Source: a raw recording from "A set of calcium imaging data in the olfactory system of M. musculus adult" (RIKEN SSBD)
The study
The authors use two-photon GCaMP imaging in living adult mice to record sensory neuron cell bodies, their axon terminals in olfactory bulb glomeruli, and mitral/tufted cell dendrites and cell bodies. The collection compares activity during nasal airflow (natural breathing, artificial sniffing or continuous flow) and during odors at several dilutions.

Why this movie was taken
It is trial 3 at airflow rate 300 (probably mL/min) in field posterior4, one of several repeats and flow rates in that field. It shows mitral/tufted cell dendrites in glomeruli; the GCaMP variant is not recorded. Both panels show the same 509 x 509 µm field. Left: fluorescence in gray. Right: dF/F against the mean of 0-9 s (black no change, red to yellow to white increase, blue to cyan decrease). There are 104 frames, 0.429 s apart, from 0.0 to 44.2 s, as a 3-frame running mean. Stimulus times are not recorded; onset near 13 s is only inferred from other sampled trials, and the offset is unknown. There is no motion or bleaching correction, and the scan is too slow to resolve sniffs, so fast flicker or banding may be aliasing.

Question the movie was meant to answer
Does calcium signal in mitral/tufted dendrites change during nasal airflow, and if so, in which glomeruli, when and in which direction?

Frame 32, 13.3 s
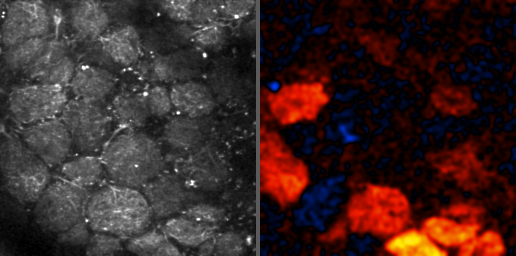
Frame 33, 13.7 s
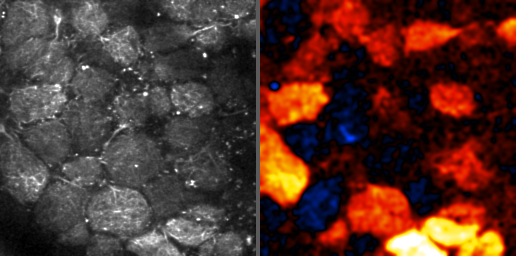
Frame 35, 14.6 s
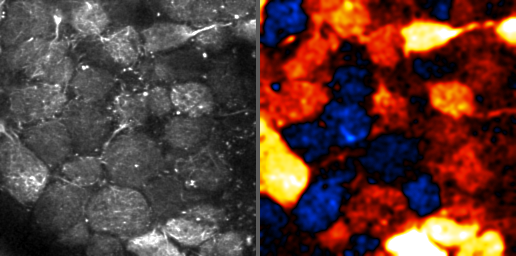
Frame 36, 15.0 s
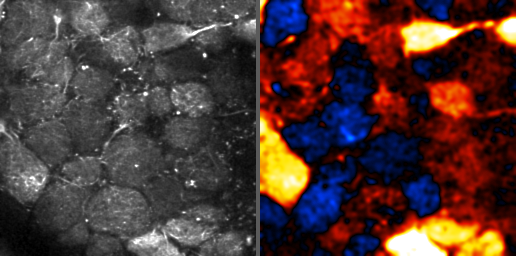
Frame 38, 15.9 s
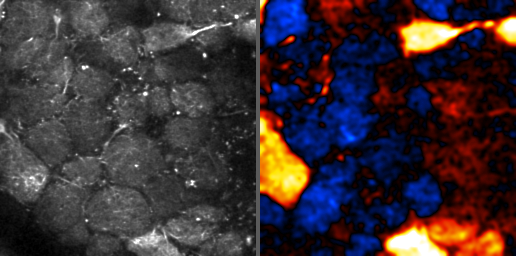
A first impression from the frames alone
Two glomeruli with the same burst-then-dip response overshoot late, on different clocks. Frames: both tufts rise at 13.3 s, peak near 14.2 s and fall below their means by 15.9 s. After probable offset near 23.6 s, the left-middle one overshoots from about 26 s and reaches 48% at 32 s. The oval sinks further at offset, crosses its mean near 30.5 s and climbs until 41.6 s. The notes report this order in all four trials, but no dip or overshoot at lower flows. Established knowledge: calcium clearance and GCaMP decay cannot raise the signal 10-18 s after input ends. Inference: strong flow starts a slow process specific to each glomerulus, such as prolonged disinhibition, rebound or neuromodulation, altered sensory-axon firing, or slow recovery from desensitised transmission. The oval's maximum so long after the stimulus is the most unusual part.

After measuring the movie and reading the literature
Strong nasal airflow delays a late glomerular overshoot
In one mouse, two smell-processing units responded briefly when strong air entered the nose, dropped below rest, and rose again for many seconds after the apparent end of the airflow, later at the highest flow than at the next lower one.

The cause could not be tested here: no sensory-axon imaging, breathing or valve trace, and no no-flow movie. Offset near 23.5 s is inferred.

What is seen: two glomeruli respond to strong nasal airflow with burst, dip and late overshoot in 4 of 4 trials at 300. In this movie the left-middle one bursts to 82% at 14.2 s, averages -19% at 17-22 s, crosses baseline at 26.2 s and peaks at 67% at 32.2 s. The oval one bursts to 56%, dips, sinks to -15% near 24.9 s, crosses at 30.5 s and peaks at 41.6 s. Half-rise times repeat within 0.3 s and 1 s.

Could processing produce it? The 3-frame mean blurs by about half a second, not ten. There is no large drift or late focus change. Aliased breathing is unlikely to repeat in four trials. Static puncta fell 3-14% during flow at 300, so focus may deepen the shallow dips; an unknown black level affects amplitudes.

The reader's low-flow contrast is wrong at 200, where both glomeruli overshoot earlier, the oval without first dipping below baseline. At 100 neither does so clearly. Overshoot is also common: 324 of 843 blocks dip and later exceed 15%, 158 of them almost without a burst.

I tested whether higher flow delays the overshoot. From 200 to 300 the median half-rise shift is 1.5 s in blocks that burst, dip and overshoot and 0.37 s in dip-only blocks. Of seven regions on bursting glomeruli, five are later at 300; one is reversed and one unordered. Two of the five differ from the pattern (one overshoots at 100 after a dip there, one hardly dips). The left-middle shift, 1.3-1.6 s, overlaps the largest dip-only shift; only the oval, 3.5-4.5 s, stands well apart. Each lower rate has one trial.

My inference, barely ahead of post-inhibitory rebound, is over-drive of a saturable stage followed by decaying residual drive. The oval's mean during flow falls from 47% at 100 to 21% at 200 and below baseline at 300. Its late texture at 300 resembles weak-flow activity more than its burst, but resembles the 200 flow pattern only weakly, and the 100 trial registers poorly. The nearest opened paper, PMC7198493, shows mechanically driven burst and silence in OMP-null sensory neurons and slow recovery in OMP-heterozygous cells with phosphodiesterase blocked; wild-type cells kept firing, which counts against this site. Sniffing can mimic offset responses, and odour washout stays open.

Left as new, if it holds: a late overshoot in intact mitral/tufted glomeruli whose timing depends on flow, at least in the oval. The source paper was not opened and may plot these traces. Evidence is one field in one mouse.

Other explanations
1. Post-inhibitory rebound or prolonged disinhibition (~33%). For: 5 of 5 dip-only components with at least 5 blocks overshoot with half-rise 24.4-27.1 s at 300, close to offset; LM's timing is near the latest of these. Against as a full account: OV's half-rise at 31-32 s, and OV at 200 overshooting without dipping below baseline.
2. Changed breathing or sniff drive after flow (~12%). For: no breathing trace; sniff bursts can mimic offset responses (PMC3610170). Against: repeats in 4 of 4 trials, different clocks in neighbours; glomerular sensitivity could mask a common drive.
3. Trace odour or retained odorant washing out slowly (~13%). Cannot be separated here.
4. Acquisition or display artefact (~4%), including focus and aliasing of breathing at 2.3 Hz scanning. Against: glomerular borders, stable late puncta and texture, 4 of 4 repeats. Focus may add to the dips.
5. Neuromodulation or another process (~3%).

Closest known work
Nearest opened: PMC7198493. Mechanical stimulation drives olfactory sensory neurons via cAMP; OMP-null cells burst then fall silent, hyperpolarisation restores firing, and recovery in OMP-het cells under PDE inhibition is delayed by tens of seconds. Same: burst, silence, slow recovery. Differs: altered receptor cells, while wild-type firing is sustained, which is against my mechanism. Left as new: the late mitral/tufted overshoot and its later timing at higher flow, in intact glomeruli.
PMC3027679 (opened): nasal flow rate reorganises rat mitral/tufted activity; only 5 s of follow-up.
PMC6768483 (opened): sensory glomeruli respond to clean-air and vacuum changes; immediate, mainly lateral bulb.
PMC3610170 (opened): sniff bursts at odour offset give apparent offset responses.
PMC5960692 (opened): odour-specific post-odour responses in flies.
PMC6597857 (opened): inhalation-linked suppression; no late overshoot in passages read.
PMC5719977, PMC8474650, PMC7335155 (opened; searched words gave no match).
Patterson et al. 2013 odour afterimage: recalled only, unverified.

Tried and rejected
Rejected: late focus or gain drift as the cause of the overshoot; duplicated frames, saturation, lateral motion; overshoot only at the highest flow (present at 200); overshoot in only two glomeruli; two pixel populations in OV (half-rise 32.2 vs 33.9 s, small difference). Narrowed after the test in a check: flow-dependent delay holds in 5 of 7 bursting regions, not all, and is large only in OV. Not rejected: a focus contribution to the dip. Fast ripples in OV at 100 and 200 left uninterpreted (possible aliasing). Not possible: regression over flow, with one trial opened at each lower rate, and any no-flow control.

